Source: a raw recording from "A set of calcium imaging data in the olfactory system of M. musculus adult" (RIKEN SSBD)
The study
The collection holds in vivo two-photon GCaMP recordings from sensory neurons, their axon terminals in glomeruli, and mitral/tufted cells of adult mice. It was made to compare activity during nasal airflow (natural breathing, artificial sniffing or continuous flow) and during odors at several dilutions.

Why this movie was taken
It is one odor trial of many, not chosen for what it shows. The mouse is alive and tracheotomized; artificial sniffing is inferred at one cycle per 0.6 s. GCaMP3 (brighter when calcium rises) is in mitral/tufted cells; that their dendrites in glomeruli are filmed is inferred. Odor: benzaldehyde 1:100 (from the file name). Onset at about 55 s is inferred, not recorded; offset is not given. Both panels show the same 509 x 509 µm field (1.99 µm per pixel). Left: fluorescence, gray. Right: dF/F against the 48-53 s mean, blurred: black no change, red +30%, yellow +80%, white +150% or more, blue -25%, cyan -50%. 88 frames, 0.429 s apart, 3-frame running mean, 39.9-77.3 s of an 81 s recording. No motion or bleaching correction; detector offset not subtracted. Single sniffs cannot be resolved; fast flicker or banding may be aliasing.

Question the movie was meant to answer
Does fluorescence change across the field around the inferred odor time, and if so where, in which direction and for how long?

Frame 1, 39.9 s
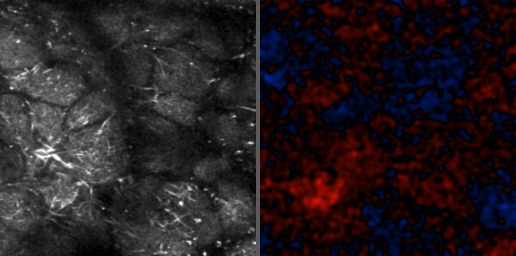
Mitral and tufted cells, the output neurons of the olfactory bulb, appear to be filmed here through their apical dendrites. GCaMP3 fills rounded patches of fine neuropil, about 50-130 µm across, separated by dark seams. These are probably glomeruli, with the seams holding unlabelled juxtaglomerular cells and vessels, and the bright branching processes are probably dendrite trunks entering their tufts.

From other work, each glomerulus collects axons of sensory neurons expressing one odorant receptor. Those axons release glutamate onto the tufts, while periglomerular and short-axon cells inhibit both sides. Calcium in a tuft therefore reports excitation minus inhibition. Airflow alone can drive sensory neurons, partly through their mechanical sensitivity (PMC8007577, PMC13116878), so artificial sniffing probably keeps the circuit active without odor. Benzaldehyde should reach only some receptors, so the test is which glomeruli rise, which fall, and for how long.

The bulb is now in its pre-odor state, about 15 s before the inferred onset. Most glomeruli sit near their later baseline, with weak, patchy differences either way. One small glomerulus beside the brightest dendrites is roughly 15% above it, and its larger neighbour about 7%. This probably reflects spontaneous or airflow-driven activity, though this first frame averages fewer samples and so is noisier than the rest.

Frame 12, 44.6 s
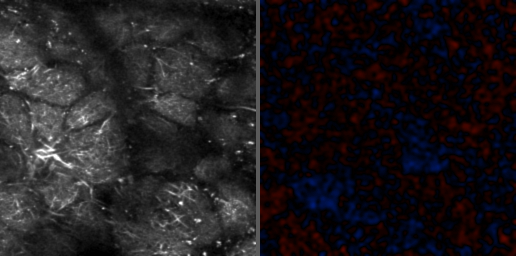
The small glomerulus beside the brightest dendrites has ended a brief bout of activity. Its GCaMP3 signal falls from about 15% above baseline to baseline or slightly below within about 0.9 s, and its larger neighbour loses its weaker rise over the same time. The dendrites hold their positions, so slow drift, which I allowed for earlier, now looks unlikely. The tufts probably stopped receiving a burst of excitation and cleared their calcium, with the drop blurred by the sensor's decay and the frame averaging. The rise was caught only in the first, less averaged frames, so its size is uncertain.

The small glomerulus then mostly stays slightly below its later baseline, by about 2-6%. This need not mean inhibition, because activity at 48-53 s could raise the reference. Elsewhere, patches the size of glomeruli dip or rise by a few percent for a second or so at different times, close to the noise. If real, they suggest inputs that reach each glomerulus with its own timing rather than one field-wide drive. This is the pre-odor variability that a benzaldehyde response must exceed.

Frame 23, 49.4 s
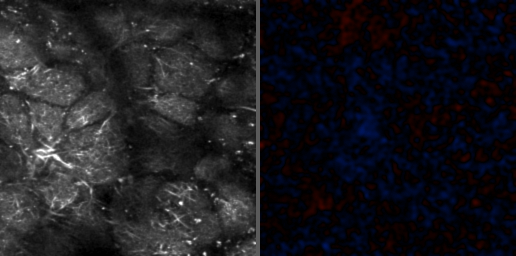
The mitral and tufted tufts stay in their pre-odor resting state, with no sustained or field-wide change in calcium. The small glomerulus beside the brightest dendrites recovers from its dip by about 46.3 s and is faintly above reference from 47.6 s. That fits my earlier caution: some renewed activity at 48-53 s may raise its reference, so the dip need not have been inhibition. A dim glomerulus across the dark central seam also loses its weak deficit by about 46.8 s.

An oval glomerulus near the bright dendrites rises weakly at 45.5 s and is back by 46.3 s. The rise follows its outline, so a brief shared input to its tufts is possible, but one so short and small could be noise or slight movement.

By 49.4 s the faint, diffuse decrease crosses glomerular borders and does not suggest a glomerulus-specific input. Deviations now shrink partly because this frame lies within the reference period, so the quieter map does not prove that the circuit has calmed.

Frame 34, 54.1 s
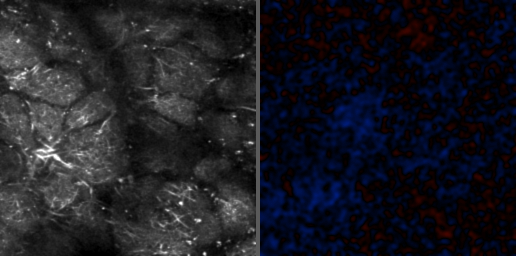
The tufts are still in their pre-odor state, and their calcium fluctuates by a few percent without settling into a sustained change. In many glomeruli the fluctuation is rhythmic, at about plus or minus 2% and with a period near 1.5 s, and each glomerulus peaks at its own phase, so neighbours at the same depth in the scan can be nearly opposite. A 0.6 s sniff cycle sampled every 0.43 s would appear at just this period, and the frame averaging would shrink it several-fold. The tufts are therefore probably driven by each puff of airflow, as airflow drives many glomeruli in other recordings (PMC13116878), with single sniffs aliased into slow waves. The dim neuropil across the seam shows no such rhythm, which argues against a common brightness artifact.

At 50.2 s the oval glomerulus near the bright dendrites rises most, by about 8%, with fainter rises in its larger neighbour and in dim neuropil across the central seam. These are gone by 51.1 s. At 52.4 s the oval dips along with a glomerulus across the seam, and by 53.2 s the small glomerulus beside the bright dendrites is low instead. Much of this coming and going may be the aliased rhythm rather than separate bouts lasting a second. The faint decrease at 54.1 s crosses glomerular borders, so it is not convincing inhibition, and no benzaldehyde response is evident yet.

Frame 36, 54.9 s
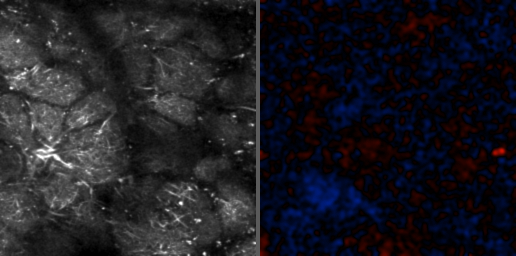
The tufts still show only pre-odor fluctuations, and no clear benzaldehyde response has begun. The diffuse decrease at 54.1 s, which I called unconvincing as inhibition, breaks up. What remains by 54.9 s is centred mainly on the small glomerulus beside the bright dendrites, about 9% low, with a weaker deficit in the oval one. The small glomerulus has been low since about 53.2 s, so its dip precedes the inferred onset. Its tufts probably lost spontaneous or airflow-driven excitation, as in its earlier lull, although local inhibition is possible.

The larger neighbour moves the other way, from slightly low to slightly raised at 54.9 s, and glomeruli above it rise faintly from 54.5 s. Opposite changes next door argue against a purely field-wide drift, but these rises are no larger than pre-odor fluctuations.

A compact spot near the far edge brightens abruptly at 54.9 s, reaching about 25-30%. It could be one active cell or process, a bright structure shifting slightly or a chance flash; it needs to persist to count.

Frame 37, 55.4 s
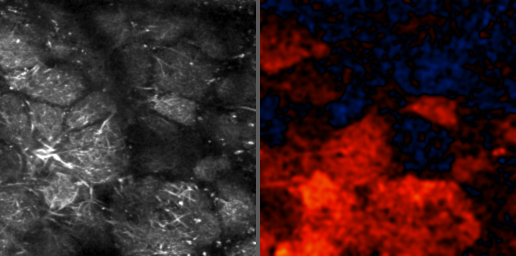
The mitral and tufted tufts of a subset of glomeruli now take up calcium almost together, the first change here that clearly exceeds the pre-odor fluctuations. Its timing fits benzaldehyde arriving, although the onset is inferred. The small glomerulus beside the bright dendrites switches within one frame from about 9% below baseline to about 36% above. Its larger neighbour, the wide glomerulus across the seam below and a compact one above that rise by about 20%, and one in the far corner by about 12%. The rises largely follow glomerular outlines while the dendrites hold position, so movement is an unlikely cause. Sensory axons are probably releasing glutamate onto these tufts. Each frame averages three samples, so the whole rise may come from the newest one, and the true jump may be up to three times larger and slightly later than it appears.

The oval glomerulus stays slightly low beside its rising neighbour, and a large glomerulus across the seam dips weakly. Periglomerular or short-axon inhibition could cause this, but so could lost background drive, and the oval was already low. The compact spot is unchanged and does not grow with the glomeruli.

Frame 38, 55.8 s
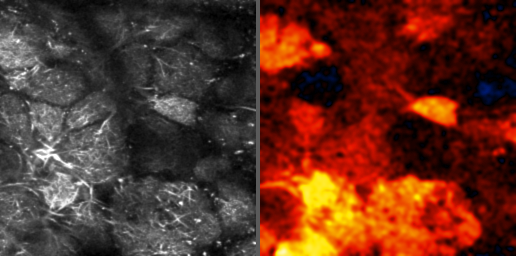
The odor-like response strengthens and recruits more glomeruli. GCaMP3 in the small glomerulus beside the bright dendrites reaches about 85% above baseline, and the dim neuropil below it about 60-70%. The wide glomerulus across the seam, the compact one above that and the far-corner one climb to about 45-60%. Their tufts are probably still receiving receptor-specific glutamate input, although the three-frame average would stretch even an abrupt rise into such a ramp.

The larger neighbour stays near 25%, so its drive has probably already levelled off. A wedge-shaped glomerulus next to the oval one and another near the upper edge now join at nearly 30%, about one sample behind the first group, perhaps through weaker or later input.

The oval glomerulus and the large one across the seam turn slightly positive, weakening my suggestion that they were inhibited. A glomerulus between two risers instead slips from about 5% above baseline to about 1% below. That fits lateral inhibition, but the change is close to noise. The compact spot is again unchanged, so it does not follow the odor-like response.

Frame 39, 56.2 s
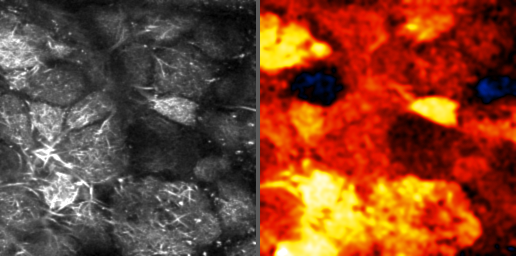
The response reaches full strength in some glomeruli while others lag or slip below baseline. The tufts of the small glomerulus beside the bright dendrites reach about 120%, and neuropil just below it about 85-95%. The compact glomerulus is near 100%, the far-corner one near 85% and the brighter half of the wide one near 60%. The small glomerulus has risen in three nearly equal steps, which is what a three-sample average makes of a single jump, so its tufts probably filled with calcium within about one sniff cycle rather than ramping. A fine process leading into the compact glomerulus brightens with it, probably a mitral or tufted dendrite sharing its tuft's activity.

The glomerulus between two risers, which I called close to noise, is only about 3% below baseline, but along its own outline while its neighbours stand at 60-90%; one near the far edge is about 4% low. Lateral inhibition by periglomerular or short-axon cells is a good candidate, though lost airflow drive remains possible, and sensory axons can themselves be inhibited by odors (PMC7335155). The dim glomerulus beneath the compact one stays near baseline.

A weaker rise, mostly 20-30%, spreads across other glomeruli and the seam, perhaps from weak input or from out-of-focus light. The compact spot is gone after exactly three averaged frames, as a flash in one sample would be.

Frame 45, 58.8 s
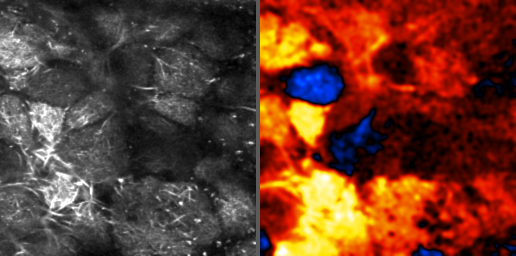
The odor-like response now separates into sustained, transient and reversing glomeruli, which suggests that inhibition is reshaping the initial excitation. The small glomerulus beside the bright dendrites and the neuropil below it stay near or above 80%, and the wedge-shaped one climbs past 80% by about 56.7 s and holds near 100%. The compact glomerulus instead peaks at about 100% at 56.2-56.7 s and falls to about 20% by 58.8 s; the wide one fades in its far half. Because neighbours stay high, odor offset alone is an unlikely cause; adaptation of its sensory axons, as reported for longer odor exposures (PMC4585128), or growing inhibition is more probable.

The larger neighbour has not levelled off, as I suggested: its tufts drop from about 30% to 12% at 56.7 s and to a few percent below baseline by 57.5 s, together with a dendrite-like process. Delayed periglomerular or short-axon inhibition fits this reversal. The glomerulus between two risers falls within about a second, reaching about -20% by 57.1 s, and stays there. It loses calcium that ongoing activity probably maintained, whether through inhibition or through less input from its own sensory axons. The far-edge glomerulus instead recovers.

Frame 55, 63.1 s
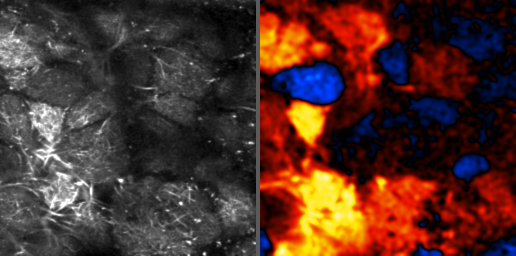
The circuit now holds a few glomeruli active while the weaker excitation decays and suppression spreads. The small glomerulus beside the bright dendrites and the wedge-shaped one stay near or above 80%, slightly past their peak, so their sensory input probably continues. The branching glomerulus across the seam falls from about 30% to roughly half that, mostly after 61.0 s, and the wide glomerulus also weakens, as adaptation or growing inhibition would produce.

A dim glomerulus next to the branching one drops below baseline from about 60.1 s, as does one above the wide glomerulus; both deepen and follow their own outlines. The far-edge deficit returns, and the compact glomerulus dips below baseline only at 63.1 s, so that is tentative. Slow periglomerular or short-axon inhibition fits, though fading out-of-focus excitation could unmask such deficits.

The larger neighbour recovers towards baseline, so its suppression was largely transient and bleaching alone cannot explain the pattern. The glomerulus between two risers stays near -25%.

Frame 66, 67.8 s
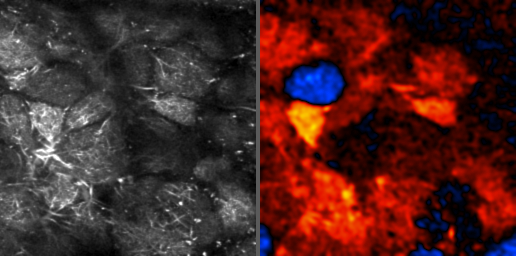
The odor-like pattern holds for about four seconds, then abruptly reorganizes between 67.0 and 67.8 s, probably as benzaldehyde leaves and its sensory drive collapses. Through 67.0 s the strong responders decay only slowly. The small glomerulus beside the bright dendrites then drops from about 70% to 30%, the far-corner one and dim neuropil below the small one fall as steeply, and the wide glomerulus halves, while the wedge-shaped one falls only from about 90% to 60%. The frame averaging alone would leave much of this ramp, so the loss of drive may be nearly a step.

At the same time the compact glomerulus and the process leading into it climb above 30%, and the branching one rises slightly again. The glomerulus above the wide one moves from about -15% to +15%, and the dim one beside the branching one also loses its deficit. Release from lateral inhibition, or rebound firing, fits this better than unmasking by fading out-of-focus light, which should have deepened the deficits. A change in airflow remains possible.

The glomerulus between two risers stays near -20%, so its suppression clears more slowly. The compact glomerulus's dip had gone by 64.0 s and was not sustained.

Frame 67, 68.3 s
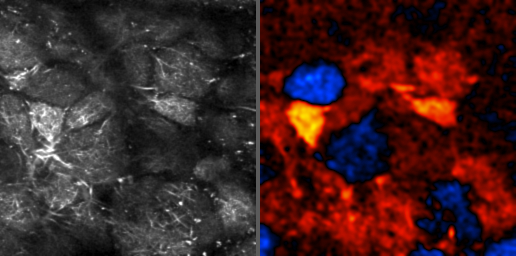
The circuit keeps reorganizing, and a second wave of suppression now reaches the larger neighbour of the small glomerulus beside the bright dendrites. Its tufts go from near baseline to about 7% below it within one frame, not yet as low as the glomerulus between two risers, which stays near -20%. The new deficit follows the glomerular outline, so probably its own input has changed. It may lose weak odor or airflow drive, or be inhibited by periglomerular or short-axon cells, as after the first rise. A patch at the margin of the wide glomerulus also falls, to about -12%.

The small glomerulus falls further, from about 30% to 12%, the dim neuropil below it to under 10%, and the far-corner glomerulus to near baseline, all within about 1.3 s of the first drop and consistent with sensory drive ending. This also shows how quickly GCaMP3 can clear here. The wedge-shaped glomerulus, however, holds at about 65%, and the compact one climbs on to about 50%. This weakens my reading of a general collapse of sensory drive: persistent input, or rebound in some glomeruli, probably contributes.

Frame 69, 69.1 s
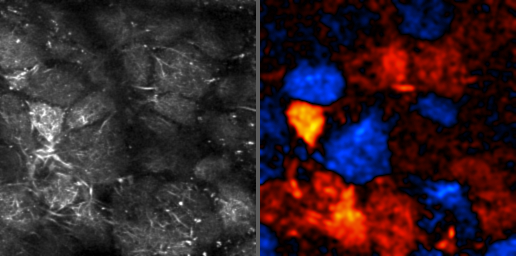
The circuit keeps reorganizing after the probable odor offset, with brief activity ending in one glomerulus and returning in another. The compact glomerulus falls from about 50% to 10% below baseline within 0.9 s, along its own outline. Its late rise was therefore a short burst, consistent with rebound firing followed by inhibition or loss of drive. The process leading into it dims too, while a fine process nearby stays raised, so these dendrites probably belong to different cells.

The larger neighbour deepens steadily to about -20%, as does the patch at the wide glomerulus's margin, and a glomerulus at the upper edge newly dips. Periglomerular or short-axon inhibition, or lost airflow drive, could cause this second wave.

The neuropil below the bright dendrites instead climbs from about 25% to 45%, and the wedge-shaped glomerulus fades only slightly. This further weakens my idea of a general collapse of sensory drive; resumed local input or disinhibition is more probable, though aliased sniffing could contribute.

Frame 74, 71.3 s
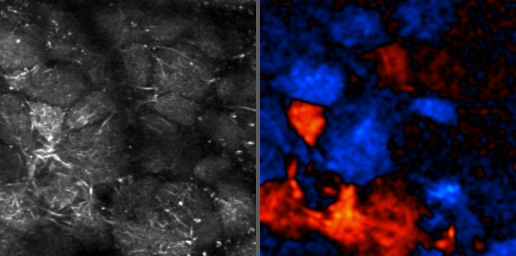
The excitation left after the probable odor offset now drains away at different rates, while reduced calcium spreads and persists. The wedge-shaped glomerulus falls from about 60% to 36% over some two seconds. Other tufts lost most of their signal in little more than a second at 67-68 s, so this is too slow for GCaMP3 decay alone, and its tufts probably still receive dwindling input. The small glomerulus beside the bright dendrites returns almost to baseline and the branching one fades. This partly restores my earlier idea of declining sensory drive, but as a staggered decline rather than one collapse.

The compact glomerulus deepens to about -25% by 70.0 s, then holds just above that. With the sustained deficits in the larger neighbour and the glomerulus between two risers, this fits prolonged inhibition or lost ongoing drive. A second upper-edge glomerulus also dips. The fainter decrease crossing borders is less specific: fading out-of-focus light, reduced airflow drive or slow drift could cause it.

The neuropil below the bright dendrites and the wide glomerulus stay raised, and the near-corner glomerulus strengthens from about 13% to 22%, so field-wide bleaching cannot explain the pattern.

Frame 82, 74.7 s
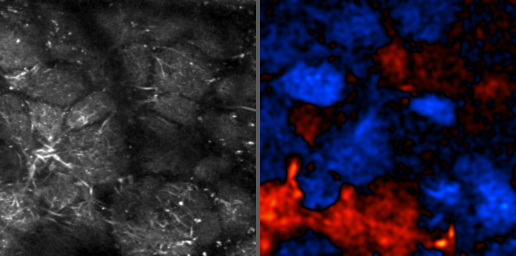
The late excitation keeps draining from the tufts, but each glomerulus follows its own course, and two more fall below baseline. The wedge-shaped glomerulus holds near 35% until 72.6 s, then drops to about 7% by 74.7 s, so its lingering input has nearly ended. The neuropil below the bright dendrites falls from about 40% to 27% by 73.0 s, then nearly levels off. The near-corner glomerulus instead climbs from about 22% to 30%, with a process beside the bright dendrites, so some local drive or disinhibition probably persists.

The small glomerulus beside the bright dendrites slips to about 12% below baseline while raised neuropil surrounds it. A glomerulus beyond the wide one, near the far edge, reaches about -20% by 73.4 s. Both fit lateral inhibition or lost airflow drive. The larger neighbour partly recovers and the oval one nears baseline, while the compact glomerulus and the one between two risers stay near -20%. These opposite courses argue against common drift or bleaching.

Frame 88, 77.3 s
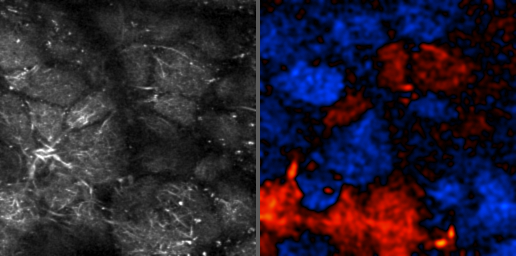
The wedge-shaped glomerulus loses the last of its excitation, while the near-corner glomerulus and several deficits persist, so the circuit has not returned to its pre-odor state. The wedge reaches baseline by about 76.4 s and is slightly below it at 77.3 s, and the branching glomerulus fades to baseline by 75.5-76.4 s.

In the last step several glomeruli rise by a few percent together: the branching one to about 9%, the oval one to about 9% along its own outline and the wide one to about 20%, while the compact one goes from about -16% to -11%. Shared network drive or waning inhibition could do this, as in the pre-odor rise at 50.2 s. However, this final frame averages fewer samples, so it lets through more of the sniff-locked rhythm seen before the odor, and the steps are about the size that rhythm would give. Two repeat trials show smaller steps in the oval, wide and compact glomeruli in the same last frame. It is therefore weak evidence for recovery.

The glomerulus between two risers stays near -20%, recovering only slightly, while the larger neighbour and small glomerulus stay about 10% low. The near-corner glomerulus holds near 30%.

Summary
Sensory neurons expressing one odorant receptor excite mitral and tufted tufts in their glomeruli, while local interneurons inhibit across glomeruli. That wiring is known from other work; here GCaMP3 reports only the net effect on the tufts. Before about 55 s, glomeruli fluctuate by a few percent, once reaching about 15%, partly in a 1.5 s rhythm that fits aliased sniff-by-sniff airflow drive. From 55.4 s a subset rises almost together, several reaching 85-120% by 56.2 s, with the small glomerulus probably jumping within one sample. Meanwhile the glomerulus between two risers falls, reaching about -20% by 57.1 s. By 58.8 s the response has split: the small glomerulus beside the bright dendrites and the wedge-shaped one sustain, the compact one fades, and the larger neighbour reverses to just below baseline. Adaptation and lateral inhibition probably shape this. Between 67.0 and 67.8 s the pattern reorganizes, probably at odor offset: the small glomerulus falls while the compact one briefly rises to about 50%. Excitation then fades unevenly, with the wedge at baseline by about 76.4 s. At 77.3 s several glomeruli are still low and the near-corner one is still raised.

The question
Yes: GCaMP3 fluorescence changes in many glomeruli, in both directions, right after the inferred onset. Frames 55.4-58.8 s show this clearly against 54.9 s. The small glomerulus stays above half its peak for about 11 s and the wedge-shaped one stays raised for about 20 s; the first rise of the compact one lasts only a few seconds. The glomerulus between two risers stays low from about 56.7 s to the end, while the larger neighbour dips twice, weakly and then to about -20%. Frames 67.8-69.1 s show the late reorganization, and 77.3 s incomplete recovery. Two repeat trials of the same field give nearly the same maps (correlation 0.9 or higher through most of the response and its aftermath, against less than 0.1 before it) and the same turning points, so the response is locked to the trial's timing and is not a chance fluctuation. Attribution to benzaldehyde is still only partial: onset is inferred, offset is unknown, and there is no blank trial to separate odor from a change in airflow. Without detector-offset subtraction, the percentages are approximate.

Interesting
1. One whole glomerulus stays suppressed for about 20 s between strongly excited neighbours, outlasting their peaks, in all three trials. Lateral inhibition of ongoing activity is a good candidate, but strong lateral inhibition reaches most mitral and tufted cells from only a few glomeruli (PMC6367436), and odors can also inhibit sensory axons (PMC7335155); lost airflow drive is possible too. I am confident of the decrease, not of its cause. Imaging its sensory axons, blocking GABA receptors locally and stopping airflow would separate these.

2. The compact glomerulus rises at onset, fades, then bursts again around 67.4-68.7 s as the small one falls and two suppressed glomeruli recover. The burst recurs at the same time in both repeats. This could be an offset response through disinhibition or rebound; some mitral and tufted cells do respond to falling odor concentration (PMC6397952). Confidence is high for the event and low for the mechanism. Recorded valve timing and varied odor durations would show whether it follows offset.

3. The near-corner glomerulus climbs from about 5% to 30% between 67 and 74 s, after most responses fall, and then holds; both repeats show this. It might reflect disinhibition or a slow rebound; confidence is high for the rise and low for its cause. The joint rise at 77.3 s is a few percent in a less averaged final frame and may only be aliased sniffing. Faster imaging with recorded airflow, longer recordings and blank trials would test both.

